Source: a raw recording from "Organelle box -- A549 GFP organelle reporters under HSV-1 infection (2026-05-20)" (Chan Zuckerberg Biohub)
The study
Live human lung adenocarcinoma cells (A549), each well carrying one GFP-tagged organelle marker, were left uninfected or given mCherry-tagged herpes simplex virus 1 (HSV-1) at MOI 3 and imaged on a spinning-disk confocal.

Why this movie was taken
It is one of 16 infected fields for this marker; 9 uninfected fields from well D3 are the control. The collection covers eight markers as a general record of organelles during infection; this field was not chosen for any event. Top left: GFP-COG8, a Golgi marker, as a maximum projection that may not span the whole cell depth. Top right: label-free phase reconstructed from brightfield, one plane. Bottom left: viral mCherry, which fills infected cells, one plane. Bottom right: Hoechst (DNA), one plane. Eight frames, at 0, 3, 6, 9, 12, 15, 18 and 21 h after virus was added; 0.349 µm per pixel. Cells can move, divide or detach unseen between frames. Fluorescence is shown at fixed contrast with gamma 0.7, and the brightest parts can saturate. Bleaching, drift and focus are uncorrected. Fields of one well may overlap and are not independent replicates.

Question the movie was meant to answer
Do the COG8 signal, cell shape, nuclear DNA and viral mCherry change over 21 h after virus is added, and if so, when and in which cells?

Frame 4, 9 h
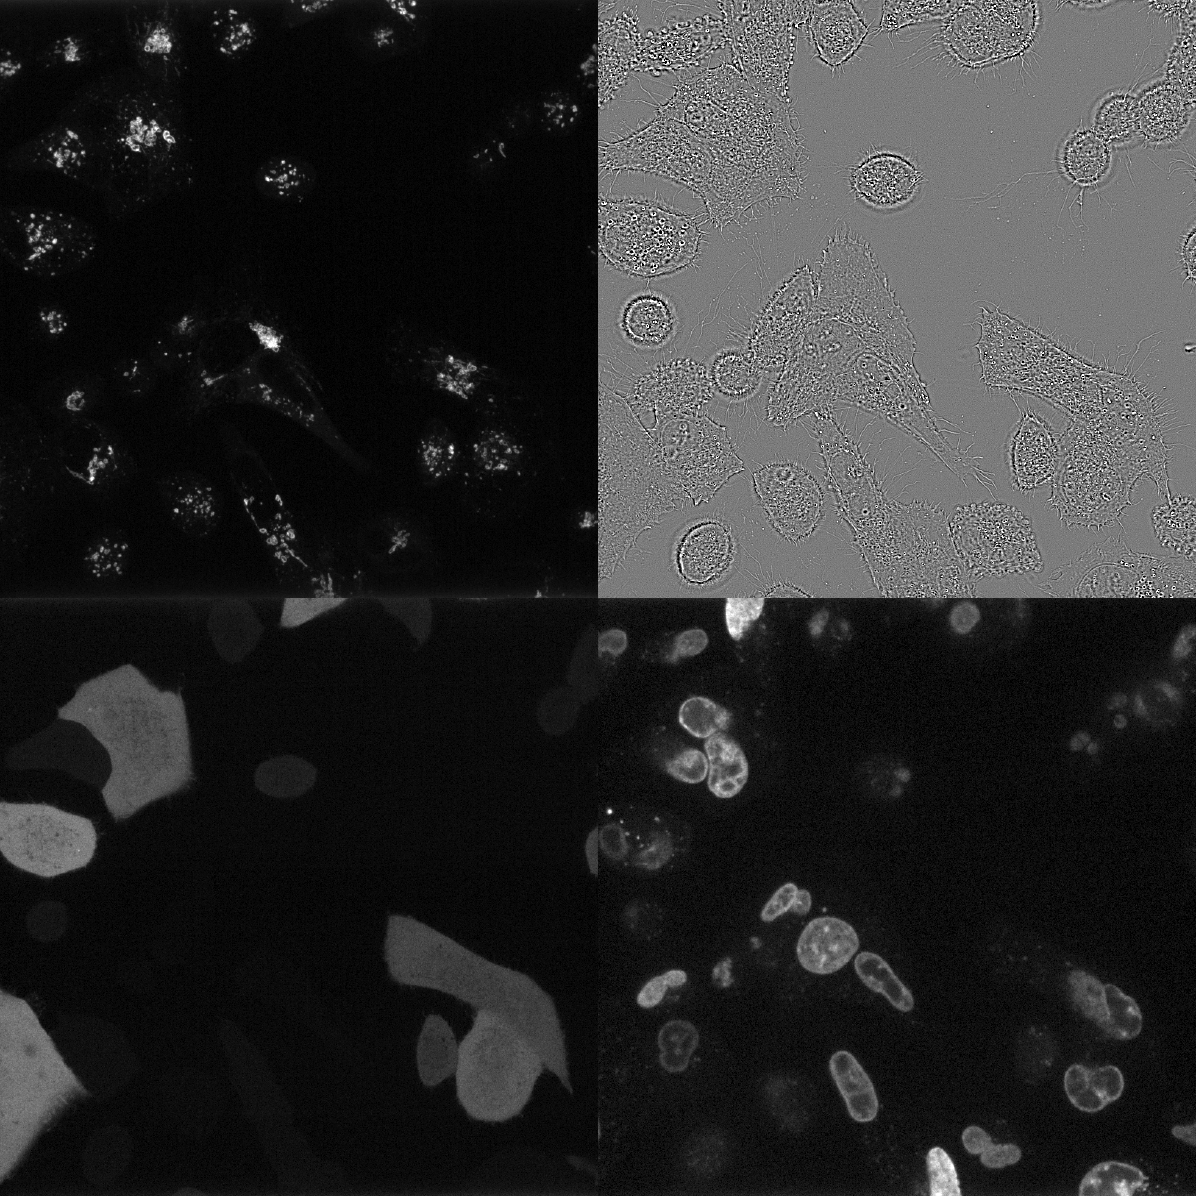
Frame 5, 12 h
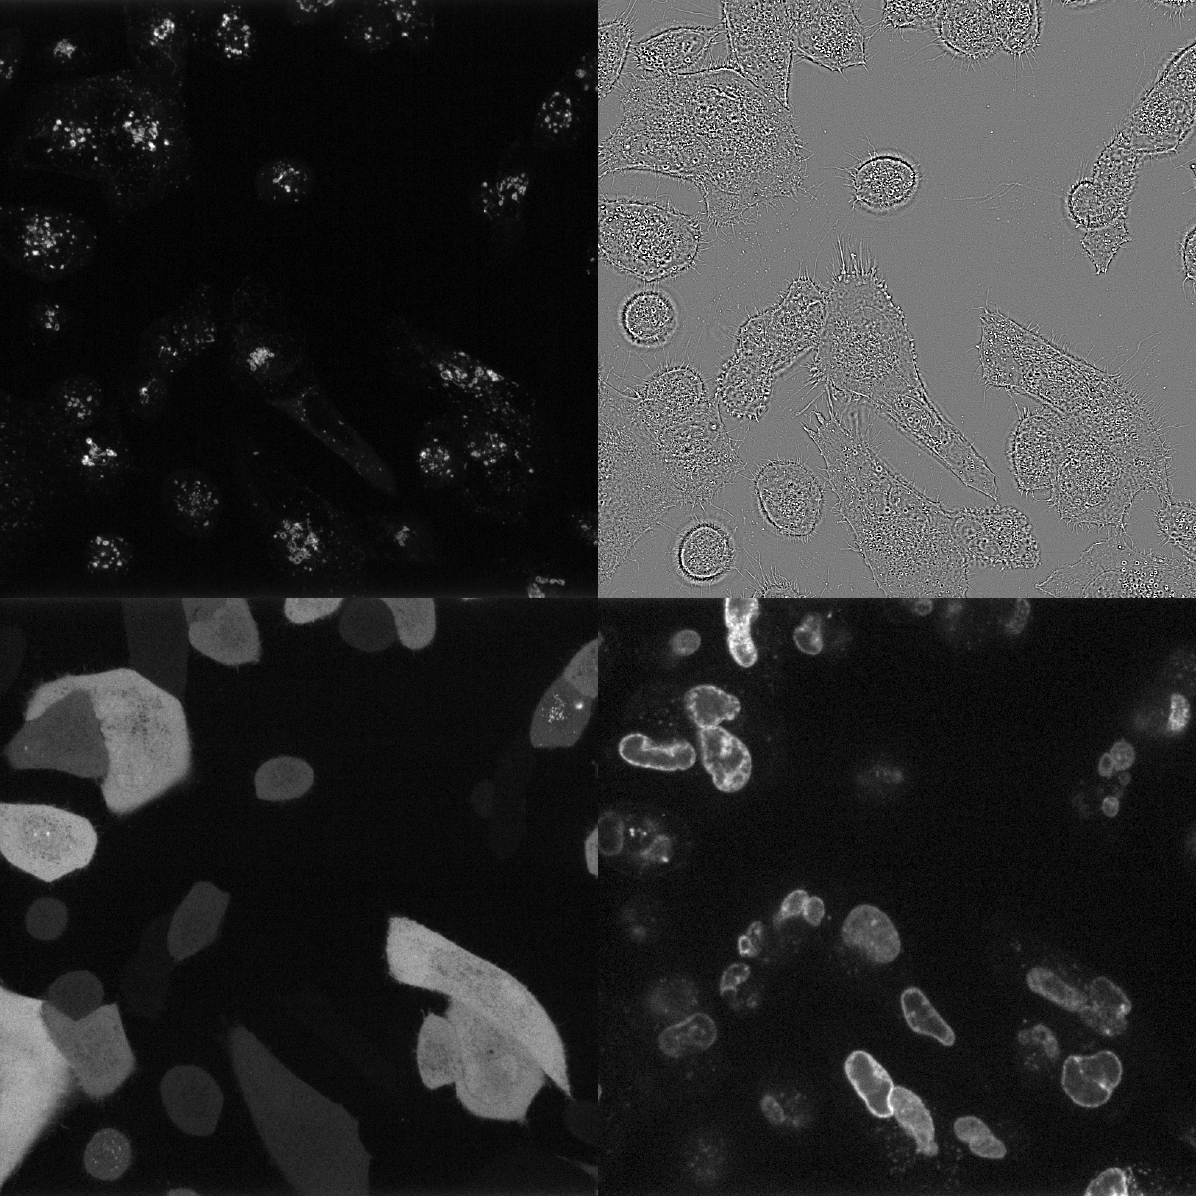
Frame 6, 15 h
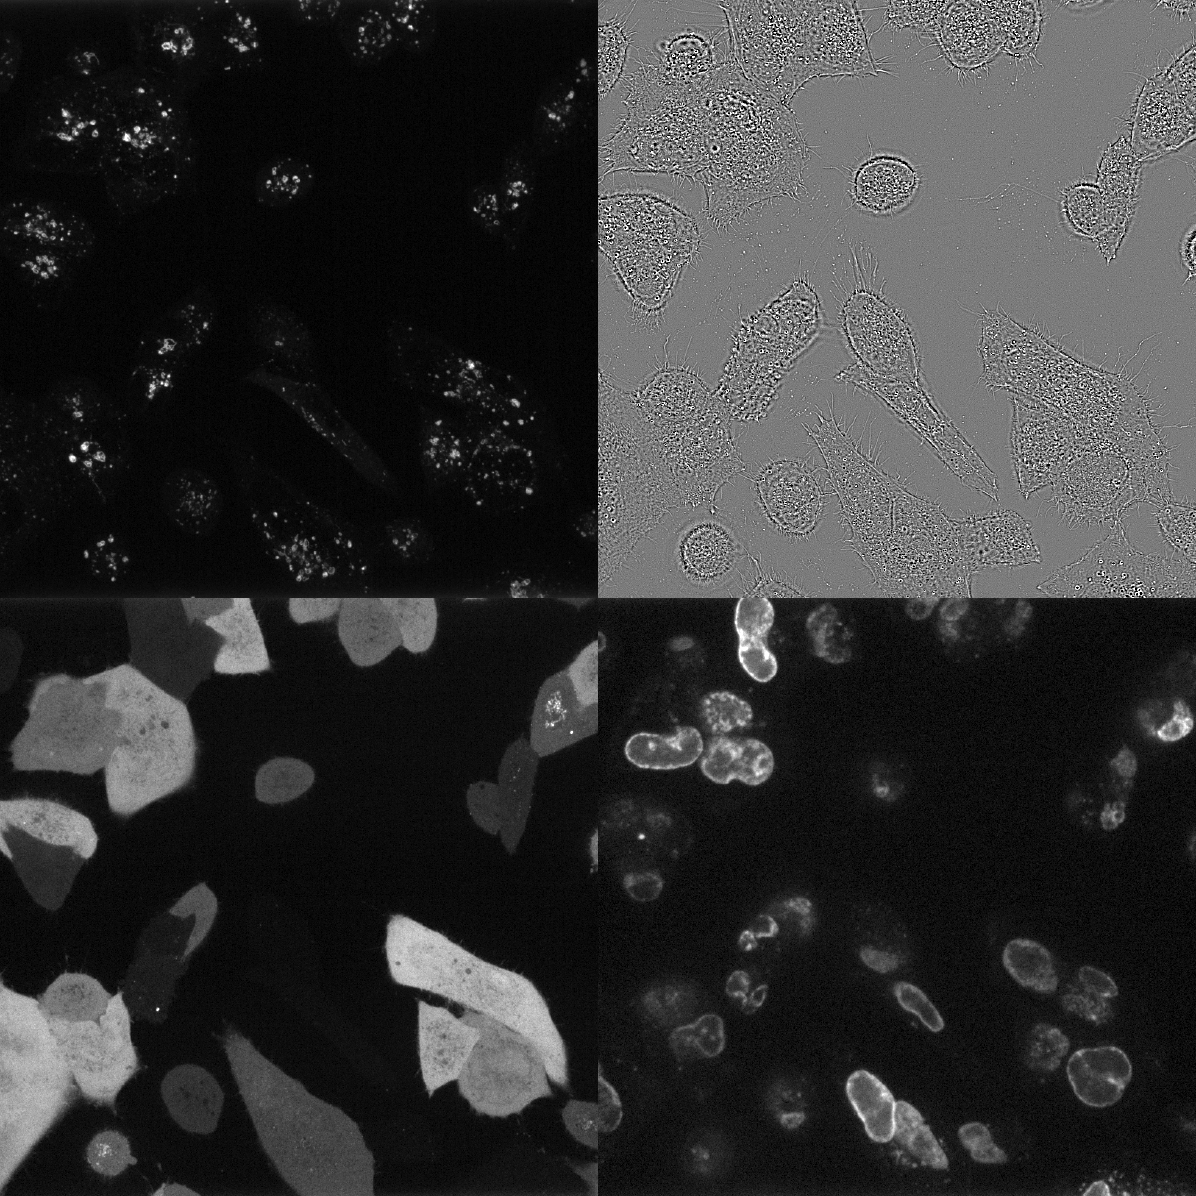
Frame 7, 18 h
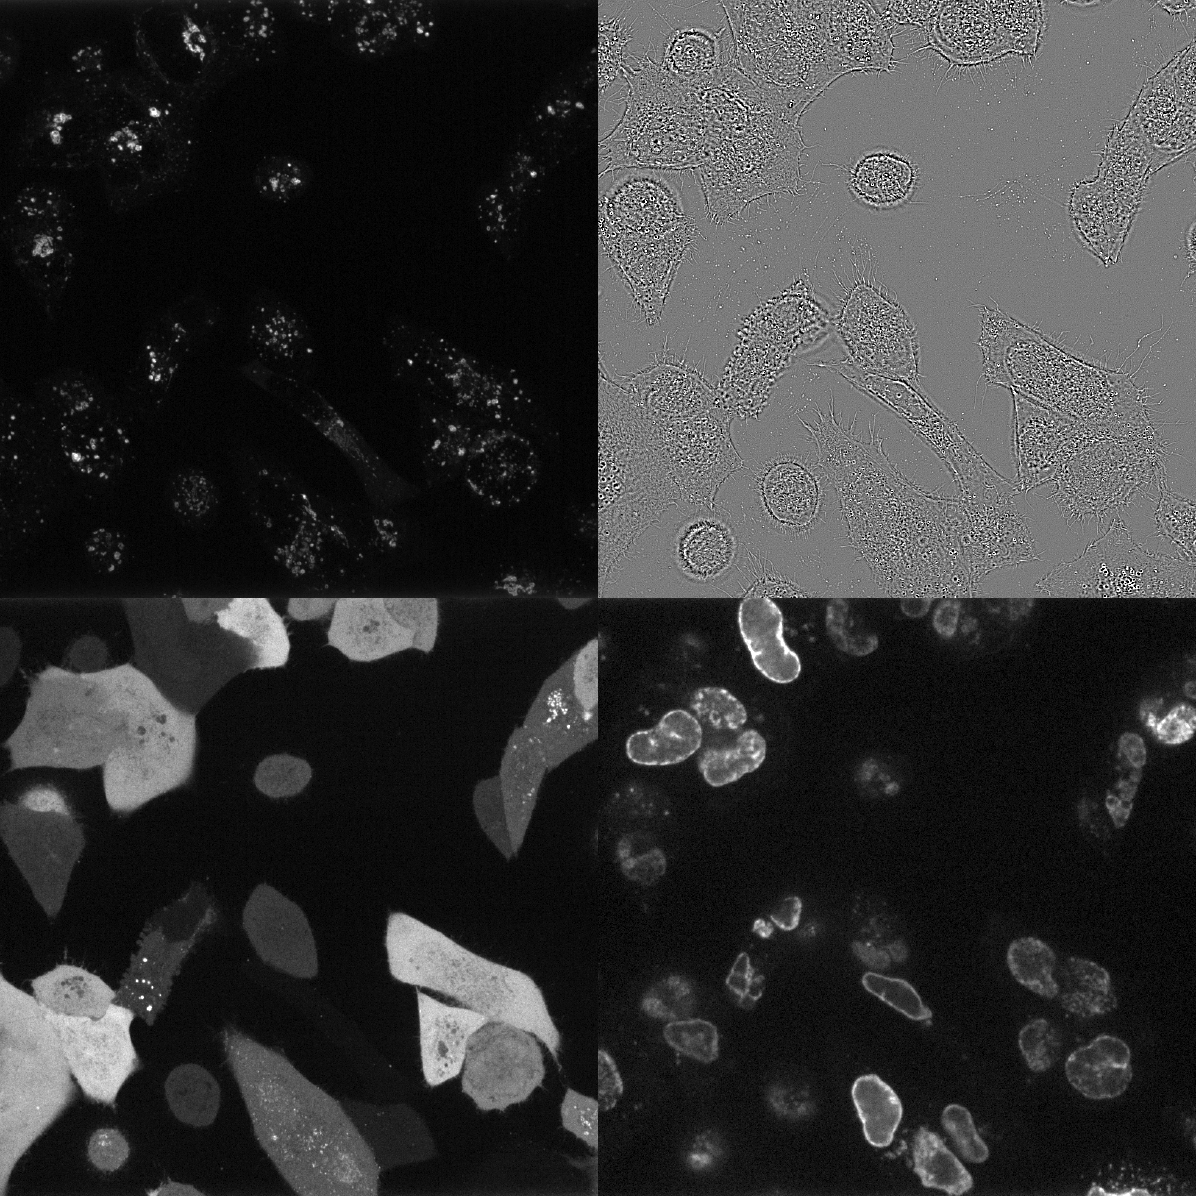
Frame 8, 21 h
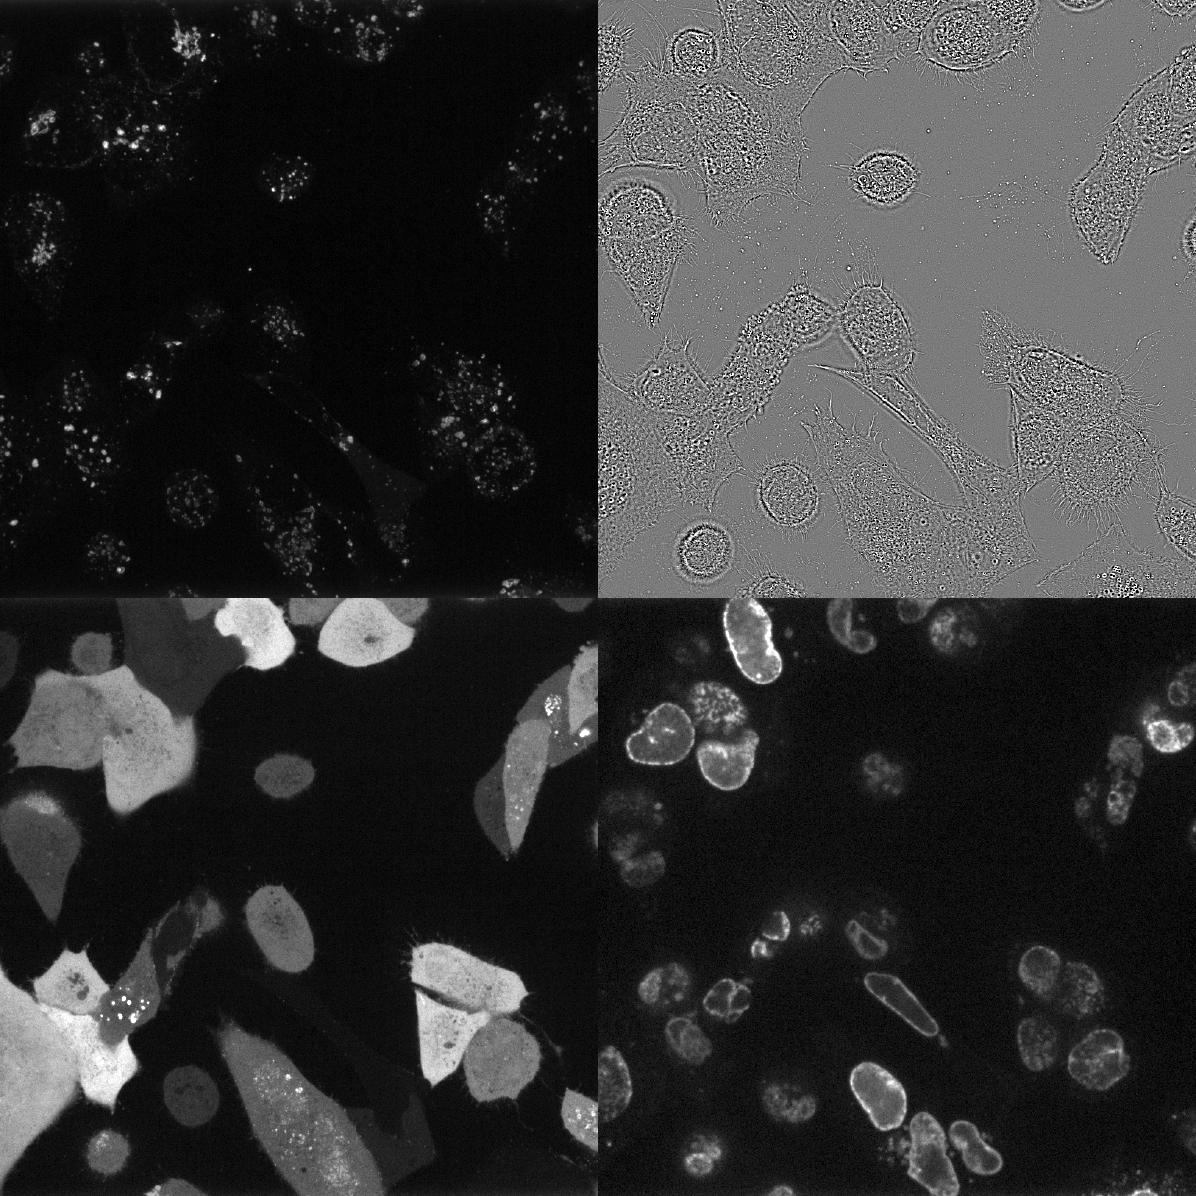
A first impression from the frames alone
Reporter brightness reverses within a touching pair as bright mCherry puncta build up in the initially dimmer cell: possible engulfment or transfer. Frames: at 12 h the upper cell is moderately mCherry-positive and its lower neighbour barely so. At 15 h the upper cell is the brighter cap, and the dim lower cell already holds one very bright mCherry punctum. At 18 and 21 h the lower cell is brighter and holds a growing group of large puncta, while the upper area is mostly a sharp-edged dim oval with thin brighter cytoplasm around it. Inference: a very bright punctum in a nearly negative cell is hard to explain by turnover of that cell's own reporter. It may have taken up material from its neighbour (trogocytosis, or engulfment of a dying cell) and collected it in lysosomes. Alternatives are overlap sliding through one plane, a large vacuole or nucleus forming the oval, or aggregation of the cell's own reporter.

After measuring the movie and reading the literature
Brightness swap among three touching herpes-infected cells
In one clump of three (not two) herpes-infected lung cells, the brightest cell fades from view while a dim neighbour brightens and gains bright spots; overlap plus late reporter production, or two cells merging, explains this better than one cell eating another, but a single image plane every 3 hours cannot decide.

What cannot be tested comes first: red is one plane every 3 h, with no depth or membrane label, so neither fusion nor uptake can be proved. This is one clump in one field; the full pattern was convincing in 0 of 3 other infected movies, all from the same well.

The reader saw two touching cells swap brightness while bright spots grew in the dimmer one, and proposed engulfment or transfer. The swap and spots are real, but Hoechst shows three cells. The dim oval is the middle cell, with its own nucleus and an almost steady signal (34, 41, 43). It is neither vacuole nor corpse.

The swap is between the outer two. From 15 to 18 h the upper area's 90th percentile falls from 191 to 68 while the lower cell rises from 43 to 118. Most of the fall is loss of bright area: 1577 pixels above 110 become 93, then 703 at 21 h. The simplest reading is overlap through the plane plus late reporter production in the lower cell (50%). A pair in C_3_7 reverses order with its boundary intact, and a dim cell covers a bright one elsewhere here.

Fusion remains a serious rival (35%). The outer cells match at 21 h (199 and 201), and the non-punctate total changes only x0.97-1.09 from 15 to 18 h in 12 of 12 mask and threshold settings. A covered bright cell kept its in-plane brightness elsewhere, unlike this one. Against it, the outer areas differ at 18 h (54 and 112), and the total then rises x1.57-1.63 in all 12 settings. The strip joining them may be a lamella.

The spots do not coincide with bright COG8 (0% of punctum pixels). They occur in 3 of 3 other infected movies. Of 6 eligible isolated infected cells, 2 had seven or more, so current contact is not required; but these two were not dim, and the reader's refuting test, equal frequency in isolated dim cells, was not met. Free mCherry forms LC3B-positive puncta in uninfected cells (PMC13399571), which makes storage or aggregation of the cell's own reporter the ordinary reading. The compartment is unknown. The first spot lies at the lower cell's far end, with the middle cell between it and the supposed donor; uptake from the lower-left group touching that end is not excluded.

Verdict: observation partly confirmed; engulfment or transfer into lysosomes not supported (8%). HSV-1 fusion is known (PMC10892784), and the record says nothing of this event. Interest is low. Red z-stacks every few minutes with a membrane label would decide.

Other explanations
1. Fusion (cytoplasmic sharing) of upper and lower cells around the unmixed middle cell: about 35%. For: match at 21 h (199, 201); non-punctate clump total changes only x0.97-1.09 from 15 to 18 h over 12 mask and threshold settings, field median x1.11; lower and upper joined at 18 h by a strip of at least 89 while the middle cell is 39; middle stays 41 to 43. Against: levels differ at 18 h; total then rises x1.57-1.63 from 18 to 21 h in all 12 settings, above the field's 75th percentile of 1.24; the strip may be a lamella of the lower cell; at 21 h the bottleneck falls to 65, though thin strips are blurred; 0 of 3 other fields repeats it convincingly.
2. Uptake from a neighbour (trogocytosis or engulfment) into lysosomes: about 8%. For: puncta arise in a dim cell touching brighter cells. Against: the first punctum is at the lower cell's far end, with the middle cell between it and the upper cell; the gain is mostly diffuse; the upper nucleus and a bright upper area remain at 21 h; some isolated cells have puncta. Uptake from the lower-left bright group, which touches that end, is not excluded.
3. Transient leakage or dying of the upper cell plus unrelated lower-cell expression: about 7%. Against: brightness returns at 21 h.
Punctum test named by the reader (isolated cells): 2 of 6 eligible isolated infected cells have 7 or more puncta in at least two late frames (main x108,y556: 8, 9; C_3_3 x280,y246: 8, 8, 7); 3 others have only 0-4, and 1 has none. Neither of the two strong cases was dim at 15-21 h (196, 391). C_3_7 and C_3_13 had no eligible cells. So contact is not required, but equal frequency in isolated dim cells was NOT shown, and earlier contact is not excluded.

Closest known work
Nearest for fusion: PMC10892784 (passages opened): gB, gD and gH/gL suffice for cell-cell fusion; the ANG strain forms syncytia in place of wild-type plaques. Differs: not live mixing between unequally expressing infected cells.
PMC13556964 (passages opened): review; syncytia are a long-known sign of alphaherpesvirus infection and depend on gB, gK, UL20, UL24. This record does not name its strain.
PMC8537622 (passages opened): review of betaherpesvirus fusion that treats alphaherpesvirus fusion as established.
Nearest for puncta: PMC13399571 (passages opened): mCherry puncta colocalise with LC3B in uninfected HeLa and HepG2 cells. Differs: no virus, not A549.
PMC6570482 (searched within; nothing on syncytia or fusion found): live imaging of unequal HSV-1 infection between cells, from its abstract.
PMC5505699 (not opened; abstract): entosis, a known form of engulfment.
What is left as new: at most one unproved example of late, selective fusion.

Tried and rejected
Vacuole as the oval: rejected, it holds a nucleus. Contact as a necessary condition for puncta: not supported, but only 2 of 6 isolated cells are strong cases. Puncta as Golgi: rejected by COG8. Global dimming: rejected, field median x1.11. Second merger in C_3_13 (x185,y265): boundary vanishes from 18 to 21 h but levels (413, 321, 395) do not match cleanly, not counted. Connectivity test does not discriminate at 15 h, when it already reads 42 because the lower cell abuts the cap. Block ratios pool blocks and include the target. My first report ranked fusion first; the 18 h mismatch and loss of bright area lowered it.
Processing: single red plane, 3 h gaps, gamma and saturation could produce the apparent fall, oval and match; COG8 is a maximum projection, so its lack of overlap with puncta is the safer direction. Gamma was inverted from the displayed grey levels with an uncertain black point.

